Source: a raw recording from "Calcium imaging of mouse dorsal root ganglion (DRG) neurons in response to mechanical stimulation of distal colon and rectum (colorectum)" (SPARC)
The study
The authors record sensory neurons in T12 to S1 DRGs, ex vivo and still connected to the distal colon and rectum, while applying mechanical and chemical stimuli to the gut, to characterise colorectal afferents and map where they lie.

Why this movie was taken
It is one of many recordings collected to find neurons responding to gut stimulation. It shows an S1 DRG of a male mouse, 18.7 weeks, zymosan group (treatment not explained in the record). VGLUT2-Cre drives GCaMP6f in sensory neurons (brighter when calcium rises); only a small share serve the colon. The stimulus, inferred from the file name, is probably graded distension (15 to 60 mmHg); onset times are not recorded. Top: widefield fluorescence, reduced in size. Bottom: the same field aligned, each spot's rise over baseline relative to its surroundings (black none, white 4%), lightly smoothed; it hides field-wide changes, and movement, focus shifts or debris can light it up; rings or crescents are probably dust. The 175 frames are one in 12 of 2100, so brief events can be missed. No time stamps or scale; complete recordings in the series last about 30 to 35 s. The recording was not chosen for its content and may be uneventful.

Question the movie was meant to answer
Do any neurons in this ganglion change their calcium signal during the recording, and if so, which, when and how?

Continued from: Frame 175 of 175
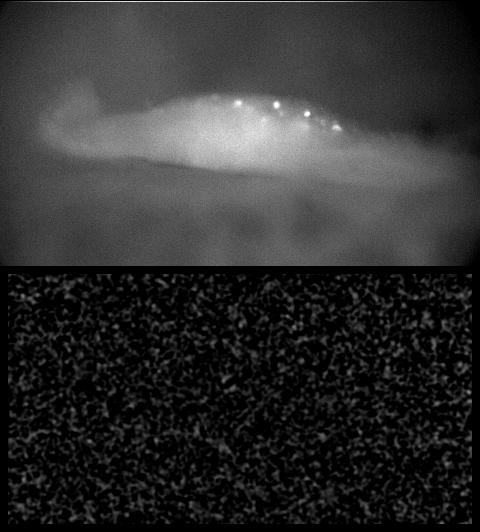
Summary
The S1 ganglion houses sensory neuron somata whose axons link peripheral tissues, including the colorectum, to the spinal cord. Stretch should open mechanically gated channels in colonic endings; spikes that invade the soma admit calcium, and GCaMP6f brightens. No visible soma clearly did this. Times assume a 30 to 35 s recording.

The first and second of four bright marginal cells began about 1 to 1.5% above baseline and slowly lost this, the first mostly by frame 57 (10 to 11 s) and the second by about frame 100 (17 to 20 s), with flickers (to about 2% near frame 33; briefly at frames 97 to 98). The tissue lay still until frame 30, then shifted repeatedly from frame 31 (5 to 6 s). From about frame 131 to 153 (22 to 31 s) the second cell showed a crescent or ring around a dimmed centre, the opposite margin formed a curved line, and the third cell, faint around frames 101 to 107, held a compact speck near 1.7%. All were lost together. The first and second cells' images broadened while the third stayed sharp, so tilt or a focus change explains this episode best.

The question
No neuron showed a convincing calcium change: none made a clear soma-filling rise and decay, and no group was recruited. The movie answers partly. In the raw view a soma-sized rise of 3% lasting about 2 s would have stood out against the ganglion's glow; one of 2% would have been missed about half the time. It therefore argues against large responses in focused cells, provided their indicator was not saturated, but cannot test weak firing or deep, blurred neurons. Frames 91, 110 and 155 show the quiet state; frame 175 has only noisier grain. The first and second cells' early elevation (frames 2 to about 100) and the third cell's late speck (frames 135 to 153) are the main candidates; the first lacks an onset and the second coincides with tilt. Few responders are expected: in a closely related preparation only 8.3% of 791 colorectal afferents lay in S1 (PMC6513768). Without stimulus times, the silence cannot be tied to distension.

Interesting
1. A few compact cells along one margin stay far brighter than the rest (frames 1 to 175), and are just as bright in another recording of this ganglion, so their brightness is no passing response. They could be neurons with high GCaMP or injury-raised calcium, or autofluorescent non-neuronal cells. Depolarising with high potassium, imaging at a calcium-insensitive excitation wavelength, and staining afterwards for neuronal and injury markers would separate these.

2. The first and second cells lose a weak elevation over the first half of the recording. Resting calcium or spontaneous firing might be subsiding, but gradual bleaching or slow loss of focus is at least as likely, so my confidence is low. Blocking spikes with tetrodotoxin plus a blocker of resistant sodium channels, with a calcium-independent reference dye, would test it.

3. The ganglion starts moving at frame 31 and is tilted or refocused around frames 131 to 153. Distension might pull it through the nerve, but perfusion or stage drift would look similar. Active gut contraction is less likely if the bath contained nifedipine, as in the related preparation (PMC6513768). I am sure of movement, not its source. Recording gut pressure alongside, then slackening or cutting the nerve, would test coupling.

